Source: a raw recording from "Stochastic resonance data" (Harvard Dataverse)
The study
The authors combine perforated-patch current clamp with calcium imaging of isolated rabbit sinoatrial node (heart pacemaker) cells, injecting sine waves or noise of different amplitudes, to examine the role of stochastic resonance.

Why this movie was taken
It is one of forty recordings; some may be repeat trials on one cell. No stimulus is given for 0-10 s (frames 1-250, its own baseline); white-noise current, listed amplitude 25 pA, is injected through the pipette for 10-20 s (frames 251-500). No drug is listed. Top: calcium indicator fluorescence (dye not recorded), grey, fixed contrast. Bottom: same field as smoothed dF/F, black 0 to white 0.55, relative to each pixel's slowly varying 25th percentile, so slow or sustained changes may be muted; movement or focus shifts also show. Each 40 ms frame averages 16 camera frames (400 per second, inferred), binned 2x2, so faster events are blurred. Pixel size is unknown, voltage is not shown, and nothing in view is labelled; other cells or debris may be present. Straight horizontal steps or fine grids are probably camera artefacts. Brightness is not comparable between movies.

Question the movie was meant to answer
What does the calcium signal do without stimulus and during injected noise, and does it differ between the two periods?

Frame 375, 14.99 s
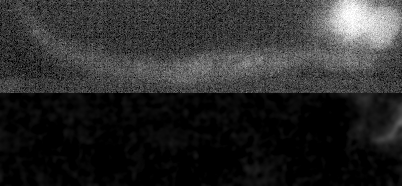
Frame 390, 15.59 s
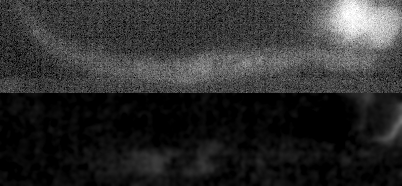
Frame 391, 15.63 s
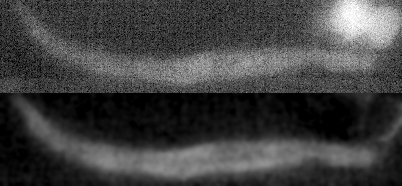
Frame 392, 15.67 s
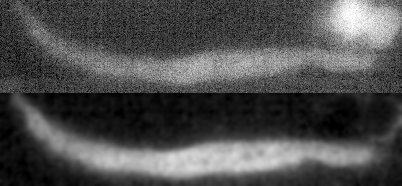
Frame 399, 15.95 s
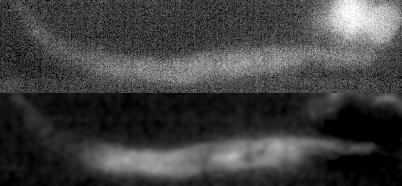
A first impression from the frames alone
Stronger local calcium releases become common mainly after the first beat, not at noise onset. My counts found 2 strong local patches in 10 s of baseline against 17 in about 8 s of noise outside the beats, and most of the 17 followed the first beat; the sampled frames from 10.18 to 11.42 s are nearly as quiet as baseline. Inference: the beat itself may load the store through L-type entry and SERCA uptake, so that one noise-assisted beat leaves the calcium clock more active for seconds. That would be a memory effect distinct from a direct action of noise. The count is threshold dependent: 32 against 44 with a lower threshold.

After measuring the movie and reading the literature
Calcium releases rise around noise; beat role undecided
In one heart pacemaker cell, strong local calcium releases were about three times as frequent in the noise half of the recording as before it, but the recording cannot tell whether the noise, the first beat or slow drift caused the rise.

The deciding tests could not be run: single beats evoked without noise, noise with firing prevented, a sham sweep, and a measure of store content. Two tests that could be run came out against a firm claim. A shuffle that keeps events clustered makes even the rise in the noise half borderline (p = 0.052 to 0.139), and the best single step lies at 9.04-9.92 s, before noise begins.

What is seen is a set of real local calcium releases. Between beats, small patches of the cell brighten for one to a few frames, and at z>5 almost none appear in negative or off-cell controls. At that threshold 31 of 44 events fall in 8.5 s of noise outside the beats and 13 in 10 s of baseline. Weak events hardly change.

The first reader placed the rise after the first beat, and suggested that the beat refills the store. In 1.7 s of noise before that beat there were 5 strong events, a rate between baseline and post-beat. Pre-beat noise differs significantly from neither. The post/pre rate ratio is 1.32 with a 95% interval of 0.50 to 4.41, so equal rates and a fourfold rise both remain possible. The movie's own dF/F panel and the low threshold follow the reader, with pre-beat noise no higher than baseline. The higher thresholds on raw fluorescence slightly favour a step at noise onset. There is no fading over the 3 s after the first beat, and resting fluorescence does not rise after it.

One of five other movies shows the proposed sequence. Recording 574 was silent locally for 10 s, had a whole-cell transient at 10.7 s, then waves and patches that died out by 16 s with noise still on. Recording 595 first looked similar but an unscaled measure did not confirm it. The other three cannot test it.

Frame averaging and dF/F scaling blur brief events and shift the counts, as the two panels' disagreement shows, but the excess in the noise half survives baseline windows of 40 to 150 frames. These procedures are therefore unlikely to create it, though they could decide where it seems to begin.

The nearest paper, the source preprint PMC13174630, already reports larger local releases under noise in 5 of 5 dormant cells and offers store loading as a short-term memory. What would be new is release following a single beat over seconds. The searches matched titles and abstracts only. My preferred account, a noise effect independent of the beat, is about 45% likely; a beat effect about 27%; drift or chance about 25%.

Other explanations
1. Beat-loaded store adding to local release (first reader): about 27%. For: dF/F panel and z>4 counts put the rise after the beat; event volume per second doubles from pre- to post-beat; 574 shows release after a beat fading in about 5 s with noise on. Against: pre/post difference not significant at any threshold; no fade in 612; resting F not raised after beat 1. Store load untested.
2. Slow drift or chance clustering: about 25%. For: best step at 9.04-9.92 s, before noise; two of five baseline events at z>6 fall at 9.56-9.92 s; circular-shift p >0.05. Against: low p values if events are independent.
3. Artefact of the drifting body, baseline filter or bleaching: about 3%. Against: off-cell and negative controls zero or one at z>5, stable noise SD, rise kept with rolling windows of 40-150 frames. The patch at 13.1 s beside the body is the least secure.

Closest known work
PMC13174630 (opened; source preprint, nearest): same cells and protocol, reports larger LCRs under noise and suggests store-load memory. Left as new, if true: LCR rate following a single beat over seconds.
PMC5612473 (opened, passages): LCRs timed from the prior AP-induced transient in rhythmically beating guinea-pig and rabbit cells; no noise, no dormant cells, no seconds-long after-effect in the passages read.
PMC3362629 (abstract opening in search only): LCRs in rabbit cells depend on SR load; no noise mentioned.
PMC8063038 (abstract opening in search only): dormant guinea-pig cells awakened by beta-adrenergic stimulation.

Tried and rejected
A less smoothed detector found weak events at similar rates in all periods (13.9, 14.0, 15.5, 12.1 per s at z>3.5): no change in weak events. Volume per event: baseline vs post-beat p = 0.017 (z>4) but 0.125, 0.497, 0.942 at higher thresholds; pre vs post p = 0.57-0.92, so larger single events after the beat are not established. Smoothing of 3, 4, 5 px kept the order. Sliding 1.72 s windows at z>5: pre-beat count 5 exceeds all 207 baseline windows (maximum 4) but only 1 of 83 post-beat windows (3 tie); overlapping, descriptive only. Recording 610 resembles the same cell but beats in its own baseline. An earlier reading of 595 as support was dropped after a check.

